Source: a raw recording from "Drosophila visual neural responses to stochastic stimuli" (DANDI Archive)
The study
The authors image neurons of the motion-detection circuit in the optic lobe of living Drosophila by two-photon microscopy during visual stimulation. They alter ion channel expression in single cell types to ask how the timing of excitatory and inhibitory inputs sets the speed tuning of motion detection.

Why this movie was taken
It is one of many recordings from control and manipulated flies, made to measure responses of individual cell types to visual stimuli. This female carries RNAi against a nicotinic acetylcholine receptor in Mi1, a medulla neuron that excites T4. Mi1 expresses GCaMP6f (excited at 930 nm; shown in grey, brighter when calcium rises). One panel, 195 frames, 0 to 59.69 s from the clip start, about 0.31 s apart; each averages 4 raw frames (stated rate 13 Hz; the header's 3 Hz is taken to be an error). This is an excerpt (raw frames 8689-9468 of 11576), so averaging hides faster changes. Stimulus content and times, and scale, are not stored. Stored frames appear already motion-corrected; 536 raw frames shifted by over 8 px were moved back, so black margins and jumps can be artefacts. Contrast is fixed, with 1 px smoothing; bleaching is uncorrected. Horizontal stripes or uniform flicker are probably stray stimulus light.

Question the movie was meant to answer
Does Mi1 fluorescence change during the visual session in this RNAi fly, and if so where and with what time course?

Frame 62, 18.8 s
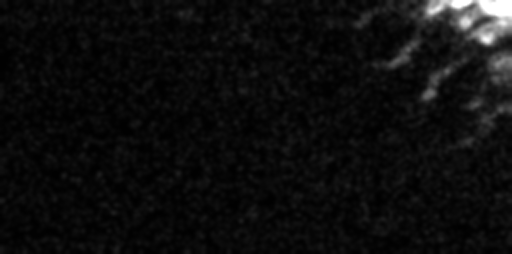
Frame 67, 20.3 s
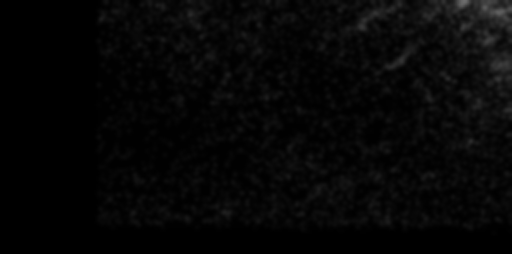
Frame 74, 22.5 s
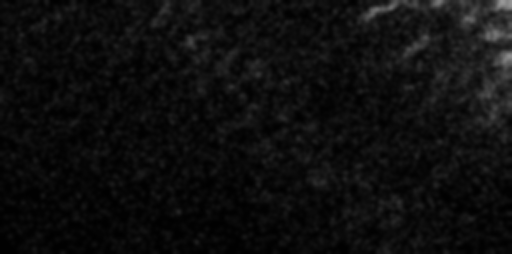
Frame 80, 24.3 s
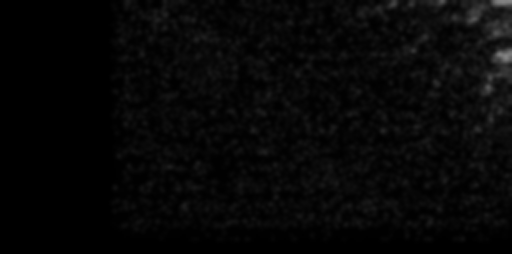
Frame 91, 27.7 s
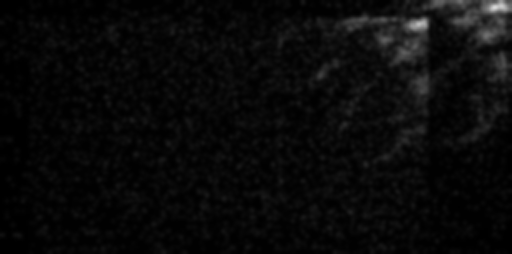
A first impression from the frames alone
The 58.8 s burst may be a repeated event: similar bursts come about 1 s before the outer columns return. Frames: the inner swellings and oblique processes brighten together at 18.8, 28.0, 39.1 and 58.8 s. Each event falls roughly 1-1.5 s before the outer neurites return (19.7, 29.5, 40.3, 59.7 s). A weaker sharpening at 8.0 s comes before the return at 9.2 s. A clear event is missing before the return at 50.2 s, where 49.2 s shows only partial recovery. The summary treated the 58.8 s event as appearing once. Inference: the bursts could be a calcium transient at a fixed stimulus phase, such as a late feature of the pattern reaching these columns, a rebound, or anticipation of the transition. They could also be a repeated depth excursion, for example a behavioural reaction.

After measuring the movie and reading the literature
Inner-patch bursts are real but not reliably timed
In one fly, some Mi1 nerve-cell branches flash strongly near the end of a repeating 5-second visual phase in three of six repeats, and no other recording shows a consistent flash there, so the timing may be chance.

The tests that would settle this finding could not be run: phase locking over the full raw recording, the stimulus log, and a structural channel. What follows rests on six cycles of one fly.

Activity in this recording alternates with a period close to 10 s. A faint horizontal stripe pattern, probably stray projector light, gives a clock independent of the inner neurites (fit 10.05 s). Outer neurites are bright with stripes off and dim with stripes on (ratio 0.40). In three of five other flies fluorescence fluctuates about twice as much with stripes off, so I infer that stripe-on is the steady interval; two flies show no difference.

Large near-synchronous bursts at 18.8, 28.0 and 58.8 s are seen: they are the three largest oblique peaks of the clip, 4-6 robust SD above median. So 58.8 s is not unique, as the first reader said. But late bursts occur in only 3 of 6 cycles. At 39.1 s there is a modest rise, and at 8.0 and 48.3 s essentially nothing. Swellings are about as bright at 16.6 and 44.6 s. Of six joint events, three are late, two earlier in the same half and one in the other half. The whole lower branch takes part only at 58.8 s, its tip also at 28.0 s.

Two bursts coincide with the end of the stripes; the 28.0 s one is over before it. No peak at an unspecified phase is significant (swellings p=0.72, obliques 0.33, joint 0.11-0.33). A late window chosen after seeing the data gives joint p=0.007-0.12, and p=0.04 for obliques, which speaks against pure chance. The test finds bursts injected in all six cycles (57/60) but usually misses them in three of six (17/60). The null therefore speaks against an every-cycle event, not against an occasional one. None of the five other movies shows a consistent late burst.

Swellings are brighter in the stripe-on half in 5 of 5 cycle pairs (p=0.001), but obliques (p=0.35) and lower branch (p=0.57) are not. The preference is also seen in 21 of 48 active tiles of the control fly, so it is not an RNAi effect. Surround suppression of Mi1 (PMC10256145) is a possible, untested cause.

Could processing produce it? Four-frame averaging blurs onset by 0.3 s; clipping lowers peaks; a registration jump adjoins 28.0 s and drift accompanies 18.8 s. None explains 58.8 s, where shifts are constant, though depth change is untested. The one-minute excerpt limits the cycle count and may make chance clustering look like timing. The source paper could not be opened.

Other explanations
1. Stimulus-edge response or end-of-epoch feature (about 20%). For: 18.8 and 58.8 s peak within one frame of the stripe edge, still high at 19.1 and 59.1 s. Against: 28.0 s peaks before the edge and is gone at 28.6 s; no burst at 8.8 or 48.9 s, a weak one at 38.9 s; no general late peak in other flies.
2. Depth or focus excursion (about 15%). For: motion is large in this recording; the registration jumps at 27.7 s, just before 28.0 s; y shift drifts from about 3 to 8 px around 18.8 s; spatial patterns differ among events, and 58.8 s fits the quiet-half baseline less well (r=0.81) than 44.6 s (0.95). Against: oblique signal is uncorrelated with frame-to-frame shift (r=-0.08); the 58.8 s frames have no shift change and existing structures gain 2.6x in place. No structural channel, so untested in depth.
3. Anticipation of the next epoch (about 3%). The session is periodic, but half of the cycles lack the event.
4. Registration, clipping or stray-light artefact alone (about 2%). Swellings are clipped, but the much dimmer obliques brighten too; stripes are far weaker than these peaks.

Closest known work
Nearest: PMC10256145 (opened in passages): GCaMP6f in Mi1, with contrast in the surround suppressing and reshaping responses. Same: cell type, indicator, a context effect that could explain swellings being dimmer during the stimulus. Differs: controlled local steps, no RNAi, no bursts before an epoch change in the passages read. Left as new: only three late bursts in one fly, timing unproven.
PMC13211874 (opened in passages): Mi1 GCaMP6f responses to full-field flashes, transient then plateau, shaped by C2 feedback. Same: Mi1 luminance-edge response, relevant to rival 1. Differs: averaged known stimuli, no pre-transition events in the passages read.
PMC7485980 (opened in passages): L2 calcium baseline and flash responses; a different cell.
PMC5737883 (opened in passages): cites Mi1 tonic components and describes a 180 Hz projector; no bursts.
PMC9474608 (source; could not be opened).

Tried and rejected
Registration jump as the sole cause: rejected for 58.8 s (no shift change), not for 28.0 s.
Bursts at 8.0, 39.1 and 48.3 s: rejected as distinct events.
Stereotyped event: compartment ratios differ between events.
Reproducible time course within the quiet half: trial-to-trial r -0.05 for swellings, 0.10 for obliques, 0.84 for outer neurites.
My own earlier wording that the transients are 'confined largely to the quiet half': dropped, because obliques and lower branch show no preference and one of six joint events (23.1 s) is in the other half.
Literature searches for spontaneous or state-dependent Mi1 activity found nothing matching.

